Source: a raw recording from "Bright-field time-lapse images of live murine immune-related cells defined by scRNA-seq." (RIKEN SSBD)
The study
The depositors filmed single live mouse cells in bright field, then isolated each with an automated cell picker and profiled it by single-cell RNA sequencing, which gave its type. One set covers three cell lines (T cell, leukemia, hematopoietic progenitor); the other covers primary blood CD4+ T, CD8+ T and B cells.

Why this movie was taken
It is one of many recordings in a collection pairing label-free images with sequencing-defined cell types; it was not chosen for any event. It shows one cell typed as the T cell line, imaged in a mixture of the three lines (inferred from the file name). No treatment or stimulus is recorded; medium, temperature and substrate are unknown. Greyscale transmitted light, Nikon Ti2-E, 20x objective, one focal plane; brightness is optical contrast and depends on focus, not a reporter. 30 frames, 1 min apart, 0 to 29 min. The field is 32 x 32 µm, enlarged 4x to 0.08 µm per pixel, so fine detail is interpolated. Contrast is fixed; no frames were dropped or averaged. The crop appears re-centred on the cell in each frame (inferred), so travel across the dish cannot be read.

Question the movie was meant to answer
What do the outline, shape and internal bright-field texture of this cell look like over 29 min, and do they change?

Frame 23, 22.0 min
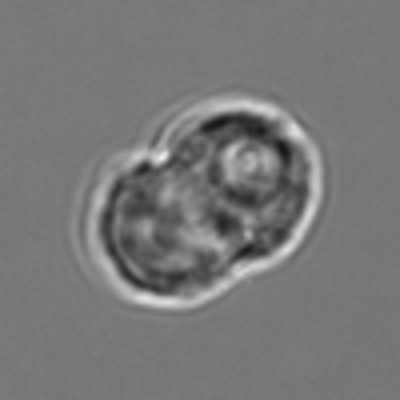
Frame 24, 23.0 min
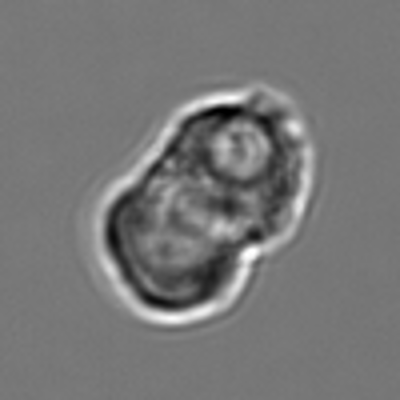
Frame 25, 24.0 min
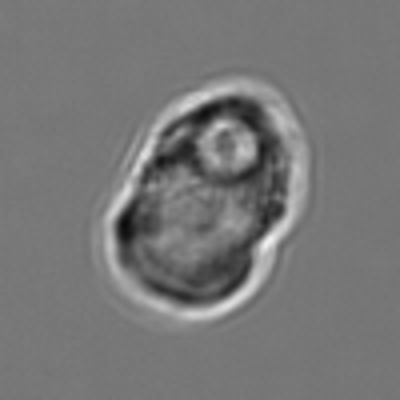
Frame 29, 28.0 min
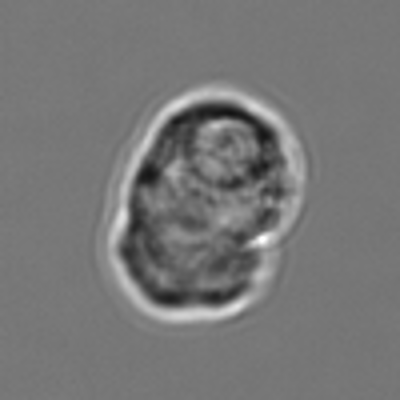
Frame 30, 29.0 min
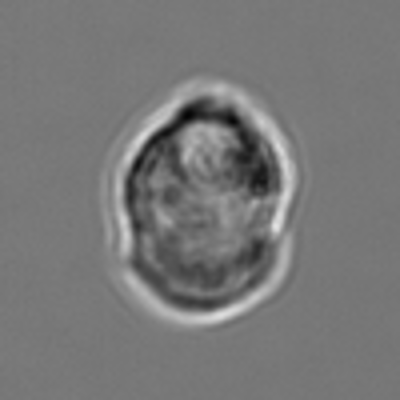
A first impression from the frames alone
The sharp cleft alternates between flanks without closing. Seen: a sharp notch with a bright point at its tip lies on one flank at 22 min, on the other at 23 min, on the first again at 27 min and on the second at 28 min, with partial smoothing between and at 29 min. The waist stays about 11-12 µm. Inference: this could be a contractile band whose two sides tighten in turn, or an oblique furrow seen as the cell rolls; neighbouring bleb swelling could deepen either crease. A steadily closing division furrow does not fit what is seen.

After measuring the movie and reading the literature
Waist creases come and go, sides not shown alternating
In one live mouse T-line cell, creases at a waist about 11 µm wide appear and fade within a few minutes on either side, but the two side switches seen are no more than chance would give, and what makes the creases was not tested.

What could not be tested comes first. The cell carries no label, is seen in one plane, and is sampled once a minute. Whether the creases come from contraction, blebs or rolling cannot be decided here, and the alternation claim failed the one statistical test available.

The cell is a T-line cell with a round vacuole-like body near one end. From about 16 min it lies side-on as two joined lobes. The first reader saw a sharp cleft hop between flanks at 22-29 min without the waist closing.

Three of the four named notches are real and deep: 1.34 µm left at 22 min, 1.10 right at 23, 1.08 right at 28, against a baseline maximum of 0.34. The fourth, left at 27 min, is 0.58 µm, under two native pixels, and lacks the bright tip. The waist stays 10.5-11.3 µm. The deeper notch keeps a similar level in 7 of 8 frames, but wanders at 16-21 min.

The right crease persists at 24-25 and 29 min, and both flanks are indented together at 16-19 min. Two side switches are matched or exceeded in 42% of shuffles for 22-29 min and 78% for 15-29 min, with no significant anticorrelation. So few frames give little power: alternation is unsupported, not disproved.

Projection could produce the apparent switching. The crop is re-centred, enlarged fourfold and flat, so a rolling cell with an uneven crease could show it on either edge. The vacuole's sideways offset hardly changes across either switch, which disfavours simple half-turns, but it changes sign at 23-24 and 25-26 min, so some turning or axis error is present. The mirror test was indecisive. Changing focus could hide or create the weakest notches; no frames were averaged or dropped according to the record.

The best-supported reading, about 50%, is local creasing without a demonstrated order on a loosely waisted, probably non-dividing cell. Swellings lie beside the crease at 22 and 28 min, but lobe asymmetry did not track crease asymmetry significantly, nor did bending or sliding.

One-sided notches were seen in 3 of 5 other movies; a reliable swap at a lasting waist in 0 of 5. Automatic flags in two movies were set aside because tracing failed in some frames.

The record mentions none of this, and no dataset paper was found. The nearest paper opened describes stochastic actomyosin waves with belt-like squeezing in swimming fly cells. What is left as new is one unlabelled example in a T-line cell. Fast 3D imaging of membrane and myosin would separate rolling from a switching ring.

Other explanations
1. Rolling or tilting of an uneven or oblique crease, or of two separate creases: about 25%. For: in-plane axis turns 17° at 22-23 min (last line, matches the axis angles); the cell looks end-on at 8-13 min, so it does reorient in 3D; and the vacuole's sideways offset changes sign between switches, -1.7 at 23 to +0.8 at 24 min and +0.7 at 25 to -0.9 µm at 26 min. Against: across the switches themselves it hardly moves, -1.6 to -1.7 µm (22-23) and -1.4 to -1.4 (27-28), where a half-turn should reverse it. The offset depends on an axis that the notches can tilt, so this disfavours only simple half-turns. Direct-versus-mirror interior match is indecisive: 0.67 v 0.50 (22-23), 0.50 v 0.53 (27-28).
2. A contractile band whose two sides tighten in turn: about 8%. For: similar axial level at 22-29 min. Against: switches match chance; both sides indent together at 16-19 min. No label.
3. Early, stalled or unstable division furrow: about 8%. For: two lobes, aspect ratio 1.36-1.56. Against: no ingression over 8 min and no separated chromosomes seen, though chromatin is unlabelled; a later division is not excluded.
4. Bending or sliding of the lobes: about 4%. Bend r = 0.14-0.18, shear r = 0.04-0.36, none significant.
5. Focus or halo effect: about 5% for the switching as a whole. Varying focus could hide shallow notches (26 min) or make the weak one (27 min), but hardly the three deep ones.

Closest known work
Nearest: PMC12148041 (opened, passages read). Drosophila fat body cells swim by stochastic actomyosin waves; actin bundles joining opposite sides squeeze the cell centre like a belt and the other sides bulge. Same: irregular, reversible central squeezing. Differs: giant fly cells, actin labelled, no crease swapping flanks in the passages read. Left as new: only an unlabelled example in one T-line cell, with cause unknown.
PMC8982894 (opened, passages read): contraction waves travelling around mouse blastomeres, about 80-150 s. Differs: embryo cells, periodic; sampling once a minute here would alias or barely resolve such waves.
PMC7028084 (opened, passages read): blebbing motility in Arp2/3-reduced primary T cells; no waist crease in the passages read.
PMC9337749 (opened): review of blebs; only a reference to Paluch 2005 was returned.
PMC4598863 (opened, passages read): rear cortex of confined Dictyostelium; not the same event.
PMC1366569 (Paluch 2005, shape oscillations): tried, not in the open collection, so not compared.
PMC4328143 (not opened; abstract opening): contractility fluctuations and amoeboid switching in zebrafish cells.

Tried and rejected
A halo-inclusive segmentation smoothed out the notches and was replaced by edge tracing. A first lobe and mirror analysis used the wrong column for the axis angle; it was discarded and redone. The redone mirror test does not discriminate, probably because the vacuole lies near the axis. The switch count in other movies was not used as a rate because tracing failed on some speckled or protruding cells.

